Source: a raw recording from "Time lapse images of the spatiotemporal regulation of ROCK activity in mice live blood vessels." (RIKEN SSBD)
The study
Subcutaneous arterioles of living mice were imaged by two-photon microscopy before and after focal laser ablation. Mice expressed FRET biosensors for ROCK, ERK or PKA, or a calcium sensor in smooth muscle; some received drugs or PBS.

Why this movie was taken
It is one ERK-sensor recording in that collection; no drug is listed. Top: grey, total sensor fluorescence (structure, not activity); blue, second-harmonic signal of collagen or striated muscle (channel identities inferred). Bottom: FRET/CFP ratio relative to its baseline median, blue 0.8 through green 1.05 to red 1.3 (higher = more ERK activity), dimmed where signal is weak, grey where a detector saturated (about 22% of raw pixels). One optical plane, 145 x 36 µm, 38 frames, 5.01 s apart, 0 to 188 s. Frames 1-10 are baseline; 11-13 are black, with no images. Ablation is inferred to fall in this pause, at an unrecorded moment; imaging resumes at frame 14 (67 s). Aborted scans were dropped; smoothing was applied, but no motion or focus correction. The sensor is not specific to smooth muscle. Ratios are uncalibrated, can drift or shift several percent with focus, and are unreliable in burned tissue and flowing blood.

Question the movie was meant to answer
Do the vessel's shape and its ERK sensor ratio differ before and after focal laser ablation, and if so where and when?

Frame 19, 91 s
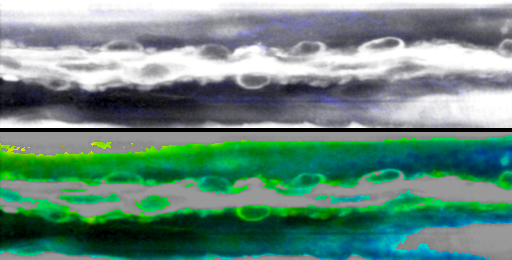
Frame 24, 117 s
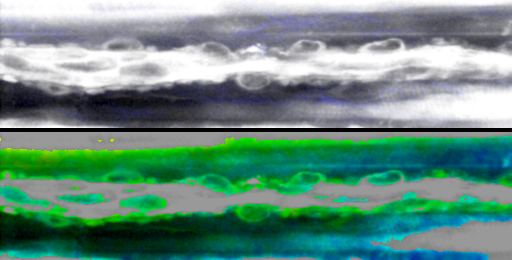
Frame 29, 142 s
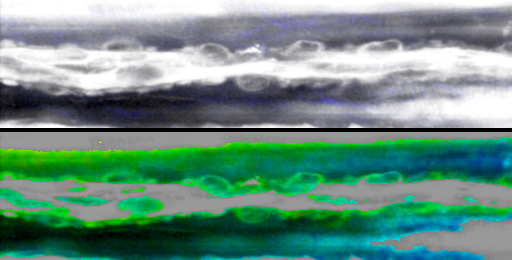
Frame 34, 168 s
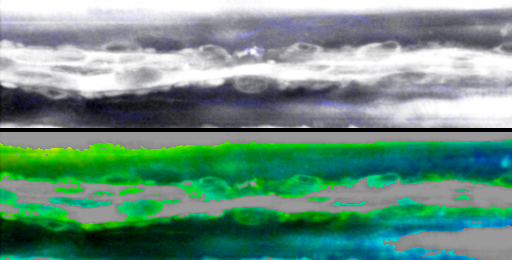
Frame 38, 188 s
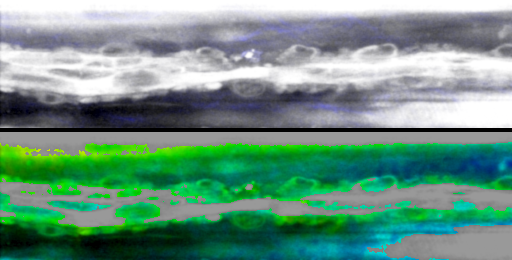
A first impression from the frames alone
Outer calibre nearly recovers but no lumen returns. Frames and notes: the outer width goes from about 11 µm (66 s) to about 15 µm (188 s), near its 16 µm baseline, yet the profile stays filled with bright tissue, slits and ovals, with no dark channel. Inference from simple geometry: a wall of 15 µm outer and 10 µm inner diameter has enough cross-section to make a solid cord of about 11 µm, which fits the first closed image. A solid 15 µm profile needs more material than that. An off-centre cut through an otherwise normal 16 µm vessel that still gave a 15 µm chord would pass less than 3 µm from the axis and should cross a 10 µm lumen. So the wall may have loosened or swollen, the lining may be folded in, the lumen may hold sensor-bearing cells or a plug, or the cross-section may be flattened. 'Relaxation or drift' alone does not explain it.

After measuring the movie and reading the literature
Closed vessel segment widens but stays shut
After laser injury, one end of a tiny artery slowly widened to about three quarters of its former outside width while no open channel or flow appeared in the imaged slice, and this one slice cannot say whether the wall swelled, flattened, or was simply cut off-centre.

What decides this case cannot be tested here: there is no cross-section, no plasma dye, and the raw detectors saturate. Part of the evidence also goes against my preferred reading.

Before injury this arteriole is an open tube. At the left its outer width is about 15-16 µm and its lumen 10-11 µm. When imaging resumes, the vessel is shut along its visible length and packed with bright tissue and axis-aligned dim ovals. The same wall cells can be recognised before and after.

The left stretch then widens for two minutes: from 9.1 to 12.2 µm at x 60-100, and from 8.5 to 11.5 µm at x 100-140. Three of six stretches gain at least 20%, and the left stretch widens at every edge threshold. No dark channel appears in 0 of 800 column readings, against 320 of 320 before injury, and no flow streaks are seen. The first reader was right about direction and missing lumen, but recovery is to about 75% of baseline. The larger figure needs a permissive threshold.

Does this width need extra material? Baseline widths predict a solid cord of about 11 µm, close to the final profile. But a model shows that saturation inflates that prediction, so the true value may be nearer 9 µm, the first closed width. If the section is round, centred and solid, the final profile would then hold roughly 1.8 times the wall. The first reader's argument survives under those conditions. They are not established: the widening is nearly all on one side of a fixed slit, as flattening or a shifting section would give, and with glare an off-axis cut of an open vessel can look solid at 12-14 µm.

The other movies show both sides. Lasting widening without a lumen repeats in 0 of 3; closed stretches regain a lumen in all three. In one, 200626_017, a bright core failed the same dark test while widening, yet blood streaks ran through it. So absence of darkness is not absence of a lumen. The lack of streaks here favours no flow, but saturation could mask them.

Averaging and display could contribute: spatial smoothing and clipping thicken edges and hide narrow lumens. They do not by themselves create a progressive one-sided widening, but a slow change of section could.

I prefer, at about even odds, partial relaxation of a closed, unperfused segment that is flattened or cut off-axis. Relaxation, pressure loss and flattening are inferred. The nearest paper I opened, a review, explains why closed arterioles need enough pressure to reopen. What is left as new is one vessel's appearance in one plane. The source paper was not found.

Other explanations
1. Off-axis cut of a partly reopened vessel, or lumen hidden by glare, about 25% (overlaps with the best explanation). For: the model with saturation gives lumen-free profiles of 12-14.8 µm from an open 15.4 µm vessel cut 3.8-5.4 µm off axis, and of 12.0-13.0 µm from a 13 µm vessel cut 2.1-3.2 µm off axis; in a centred cut a lumen of up to 2.4-4.8 µm can be hidden under strong gain (blur and gain assumed). A sister movie shows an open lumen that fails the dark test. Against: no flow streaks here, although saturation would mask weak ones; outer tissue keeps matching frame 14 (r about 0.96 at top), but it is smooth and tests axial shift weakly.
2. Swelling or loosening of the wall, about 15%. For: area excess if the section is round and centred; the lower part of the profile nearly doubles. Against: no volume or wall-area measurement; greatest in an outlying stretch, not at the burn.
3. Lumen filled by sensor-bearing blood cells or a plug, about 5%. For: thrombi form in two sister movies. Against: core already filled at the first closed frame, with axis-aligned nuclei; no granular aggregate or moving cells seen.
4. Outer edge includes adventitial cells or background, about 5% as sole cause. It explains 15 rather than 12 µm, but the left stretch widens at every threshold.
The slit may be a residual lumen: its blue/green colour (0.48-0.72) lies between the larger ovals (0.31-0.54) and baseline lumen (0.68-0.91). Suggestive only; ratios beside saturated pixels are unreliable.

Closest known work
Nearest opened: PMC12941644 (keyword passages; review). Closed arterioles arise when smooth-muscle tension exceeds luminal pressure and reopen only once pressure exceeds the closing threshold. Same: a segment can stay shut while flow is absent. Differs: no imaging of a profile that widens without a lumen. Left as new: only that one-plane appearance, in 1 vessel, cause untested.
PMC7383902 (opened at keyword passages): intravital FRET review; the hits concern ROCK in cancer, not this experiment.
PMC13578819 (abstract only): vas deferens by intravital two-photon FRET; a normally collapsed, wrinkled segment is opened by flow. Same: flow opens a folded tube. Differs: organ and setting.
PMC8395146 (abstract only): pial microvasospasm and leukocyte plugging by two-photon imaging. Same: arteriolar spasm. Differs: brain haemorrhage model; no wall-area question in the abstract.

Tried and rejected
A check's automatic baseline widths and integrated intensities were wrong on open vessels and were discarded for a check. A check's closed-cord routine is meaningless once a lumen opens, so only closed frames were used. A check's outer widths in closed vessels run low, because they follow an internal bright band (e.g. 7.8 µm against 10.6), and some open ones hit the search limit; its dark-run counts are used, and its 200626_017 widths only as a rough trend. That dark-run test is imperfect: it fails at 200626_017 x 280-310 after reopening, where the lumen is plainly visible. Nuclear-oval growth ran into the window edge and was not used. Bottom-left tissue match at frame 38 was cut off by the frame edge. Axial shortening could not be measured because landmarks were inconsistent. Flow-streak index is weakened by saturation and normalisation to the core; at 200626_017 x 280-310 it did not separate open from closed (0.038-0.066).

